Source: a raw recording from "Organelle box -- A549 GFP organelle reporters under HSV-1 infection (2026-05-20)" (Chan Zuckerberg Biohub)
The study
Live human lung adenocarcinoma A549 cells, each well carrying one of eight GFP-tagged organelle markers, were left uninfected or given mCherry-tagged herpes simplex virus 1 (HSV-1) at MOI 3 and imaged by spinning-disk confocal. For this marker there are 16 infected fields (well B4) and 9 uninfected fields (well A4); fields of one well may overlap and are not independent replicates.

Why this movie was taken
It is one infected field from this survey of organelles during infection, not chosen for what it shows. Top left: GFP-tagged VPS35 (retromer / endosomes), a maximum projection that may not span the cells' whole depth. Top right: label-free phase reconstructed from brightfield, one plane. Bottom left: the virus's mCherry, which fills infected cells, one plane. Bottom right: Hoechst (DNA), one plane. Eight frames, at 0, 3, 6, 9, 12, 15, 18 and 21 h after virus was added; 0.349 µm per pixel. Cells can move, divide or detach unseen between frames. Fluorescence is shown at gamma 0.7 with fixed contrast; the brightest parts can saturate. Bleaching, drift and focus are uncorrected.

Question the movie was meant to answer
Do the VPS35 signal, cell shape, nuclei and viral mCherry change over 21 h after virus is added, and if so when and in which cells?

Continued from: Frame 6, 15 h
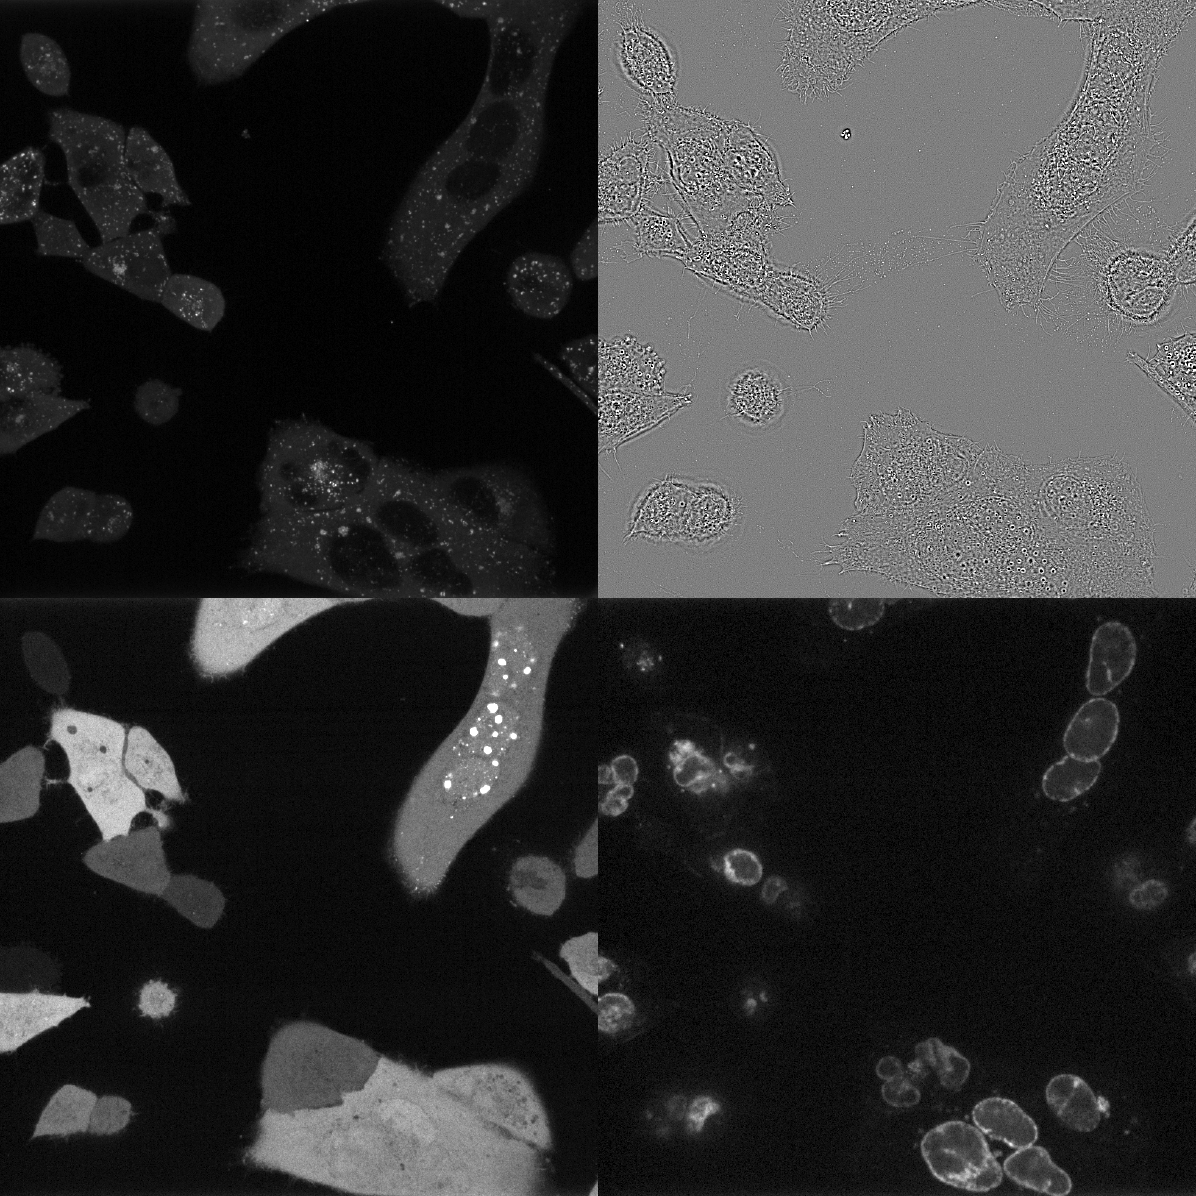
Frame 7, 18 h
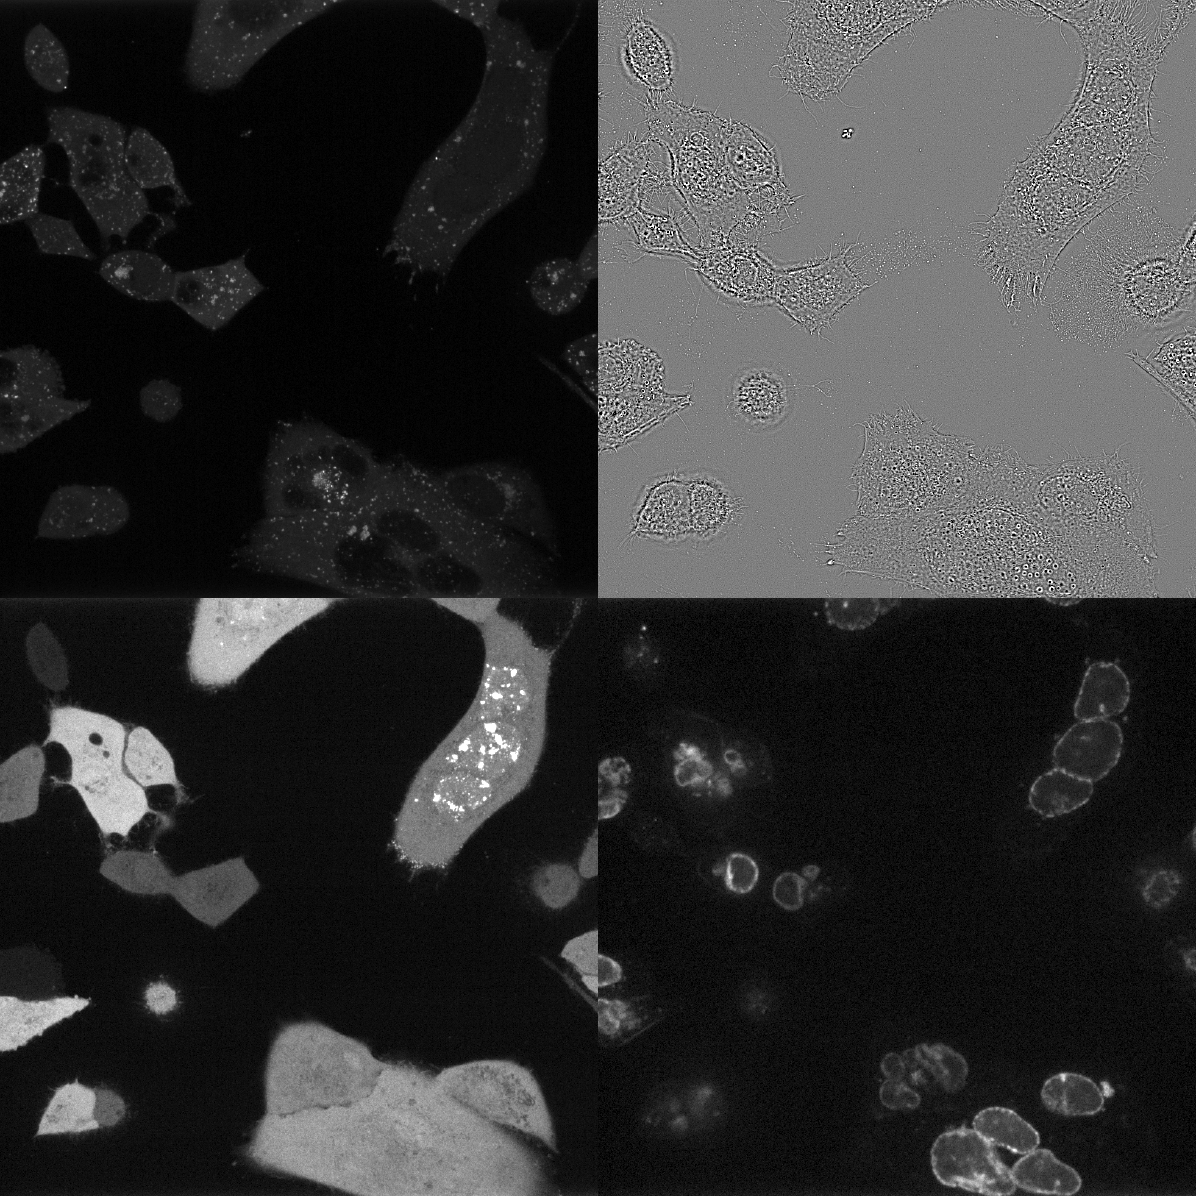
The strand's nuclei stop excluding VPS35, the sharpest change of this interval. At 15 h the signal over them was under half that of the surrounding cytoplasm; now the two are nearly equal. Nuclear signal has itself risen by more than half while the cytoplasm dimmed, so loss of cytosolic protein alone cannot explain it. GFP-tagged protein is probably entering, as it may have in the dimmer cell below the upper-left cluster, although changed thickness over the nuclei could contribute to a projection. In other work, HSV-1 dilates nuclear pores and impairs the envelope [PMC6584977]. The main lower-island cell, also strongly positive, still excludes VPS35 from its nuclei, so the change does not simply follow mCherry level.

In the same nuclei, the large round mCherry bodies have become numerous irregular clumps, still mostly inside the Hoechst outlines. Chromatin rims persist, so the nuclei have not grossly collapsed. mCherry puncta have reappeared along the strand's retracting tip, perhaps virions or viral material on adhesive fibres.

The late island cell keeps its VPS35 cluster between nuclear lobes, and its neighbour has gained a clump, so retromer clustering can last for hours. The late cell's mCherry has risen closer to its neighbour's, but their visible border favours catching up over full fusion. The weakly positive bridging cell has re-spread, again separating rounding from death.

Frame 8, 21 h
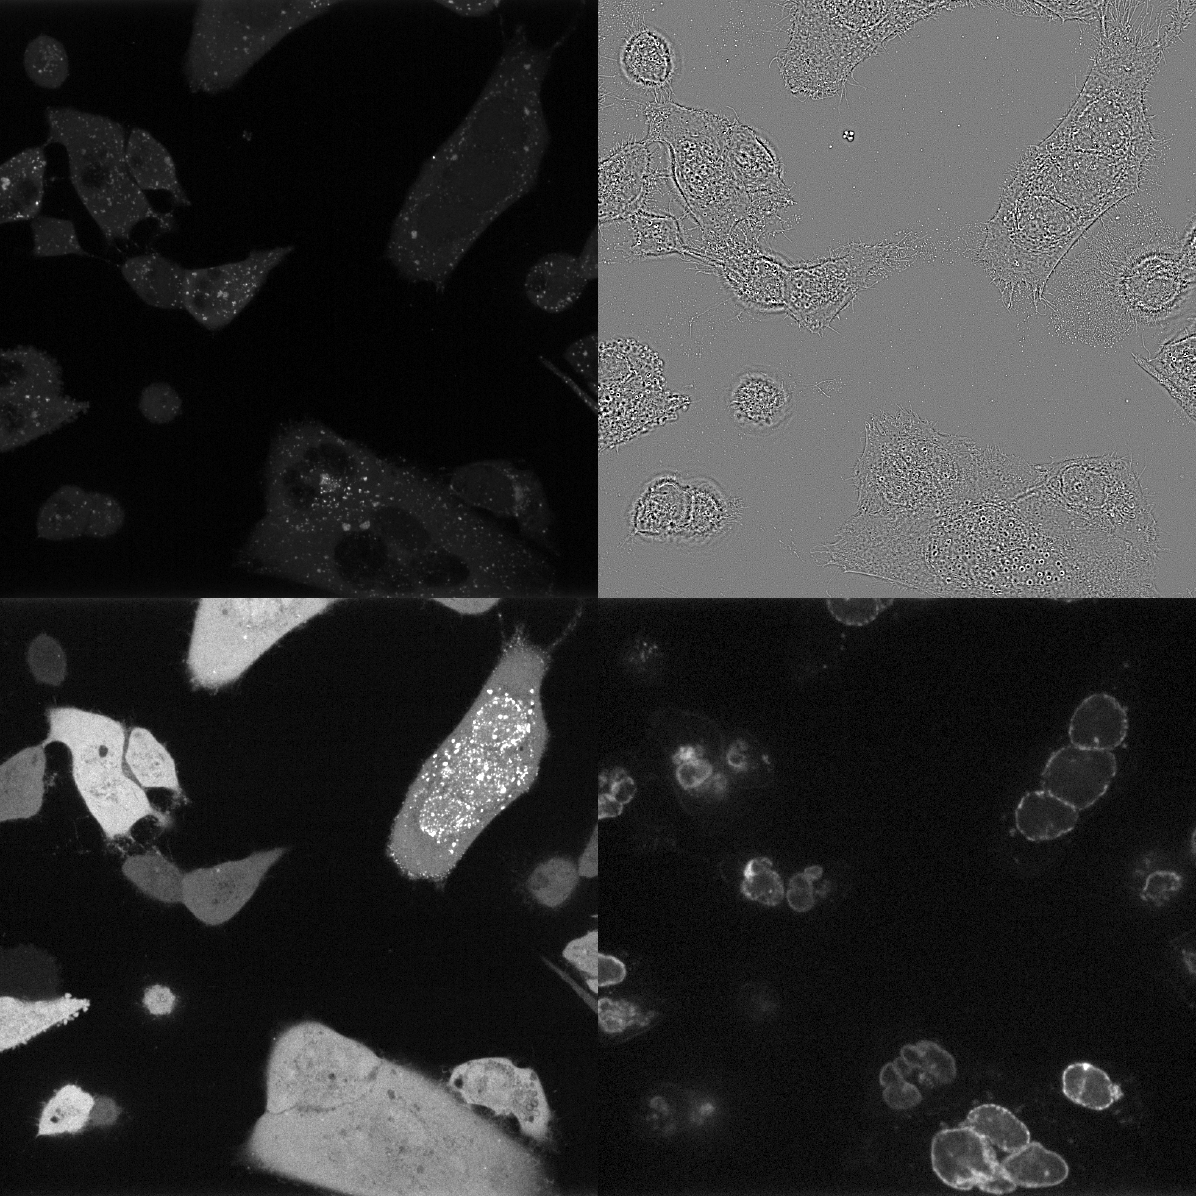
The strand cell's viral assemblies are redistributing. Its irregular mCherry clumps have given way to many smaller, round bodies that now lie between and beyond the three nuclei as well as over them, while others line the cell edge. About a quarter of their area now falls outside the Hoechst outlines, up from roughly a seventh at 18 h; nuclear release, cytoplasmic assembly or a different focal plane could explain this. The strand's nuclei still show no VPS35 shadow, so their leakier state, if that is what it is, has lasted and preceded this spread. Continuous Hoechst rims argue against gross nuclear breakdown. The strand has also pulled away from the cell above, leaving a tapered tip with thin fibres, probably through contraction or weakened adhesion.

The right-hand cell of the lower island has retracted too, opening a gap along its border that argues against full fusion there. The late island cell's nuclear lobes now have clearer rims, consistent with chromatin displacement.

VPS35 clustering is loosening: the clump below the upper-left cluster has gone and the late cell's is more scattered. Puncta remain, so retromer has not wholly left endosomes.

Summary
Retromer, marked by VPS35, sorts endosomal cargo, while HSV-1 expresses its genes and replicates in the nucleus. At 0 h, VPS35 marked many probable endosomes over a cytosolic haze, and the cells were mostly spread. By 3 h several had retracted or rounded before any mCherry was detectable. Viral mCherry appeared at 6 h in some cells, then rose and reached later cells through 21 h; one left-edge cell stayed only weakly positive. In positive cells, several nuclei enlarged and became rim-bright from 6–12 h, consistent with replication compartments displacing chromatin; the late cells followed at 15–21 h. VPS35 puncta and haze dimmed, but puncta persisted, and local clusters formed near some nuclei from 12 h, the first gone by 21 h. VPS35 shadows faded over one nucleus by 15 h and over the strand's three by 18 h. Cells contracted, separated and sometimes re-spread, so rounding was not simply death. Two groups of three nuclei, in the strand and in the lower island's main cell, came to share continuous mCherry by 6 h and are the best syncytium candidates; borders argue against full fusion elsewhere.

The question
Largely yes. mCherry is at background at 0 and 3 h, first visible at 6 h, then brightens in a staggered order between cells (9–21 h). Rim-bright, enlarged nuclei appear in the strand and lower island by 9–12 h and in late-expressing cells by 15–21 h; three uninfected fields show no such widespread change, though Hoechst is a single plane and dims without virus too. Cell shape changes from 3 h, before mCherry: the area covered by cells falls from 50% to 40% at 3 h and 29% at 21 h, whereas in those uninfected fields cells keep spreading. The density of detected VPS35 puncta halves by 21 h here but falls only about 5–11% without virus; the haze falls about 44% against 24–26%, so part of the haze loss is not viral. Two other infected fields behave alike. The effects on puncta and shape therefore go with infection at the field level, but all controls come from one well, and geometry still limits cell-by-cell VPS35 readings.

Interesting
1. In the strand, large, round mCherry bodies lying within the nuclei (9–15 h) become irregular clumps at 18 h and many small bodies, partly beyond the nuclei, at 21 h. They could be viral assemblies fragmenting or being redistributed, or reporter aggregates. The change is clear, its meaning uncertain. Test with z-stacks, capsid and lysosome labels, and electron microscopy.

2. The strand's nuclei lose their VPS35 shadows between 15 and 18 h, as their signal rises by more than half and their mCherry bodies break up. The dimmer cell below the upper-left cluster does the same by 15 h, and single cells in another infected field also do, while the main lower-island nuclei still exclude VPS35 at 21 h. GFP-tagged protein is probably entering; HSV-1 dilates nuclear pores in other work [PMC6584977]. Cytoplasm above and below could instead mask the nuclei in projection. Confidence is moderate. Test with optical sections, an inert size-graded reporter and nuclear pore staining.

3. Ring-like bodies become conspicuous in phase across the main mCherry-bright cell of the lower island from about 12 h, especially at 21 h. A multinucleate cell in another infected field has them too, but cells sampled in three uninfected fields do not. They could be swollen endosomes, other vacuoles or lipid droplets, perhaps reflecting disturbed trafficking. The accumulation is fairly clear, its identity unknown. Test with dextran, LAMP1 and neutral-lipid dyes.

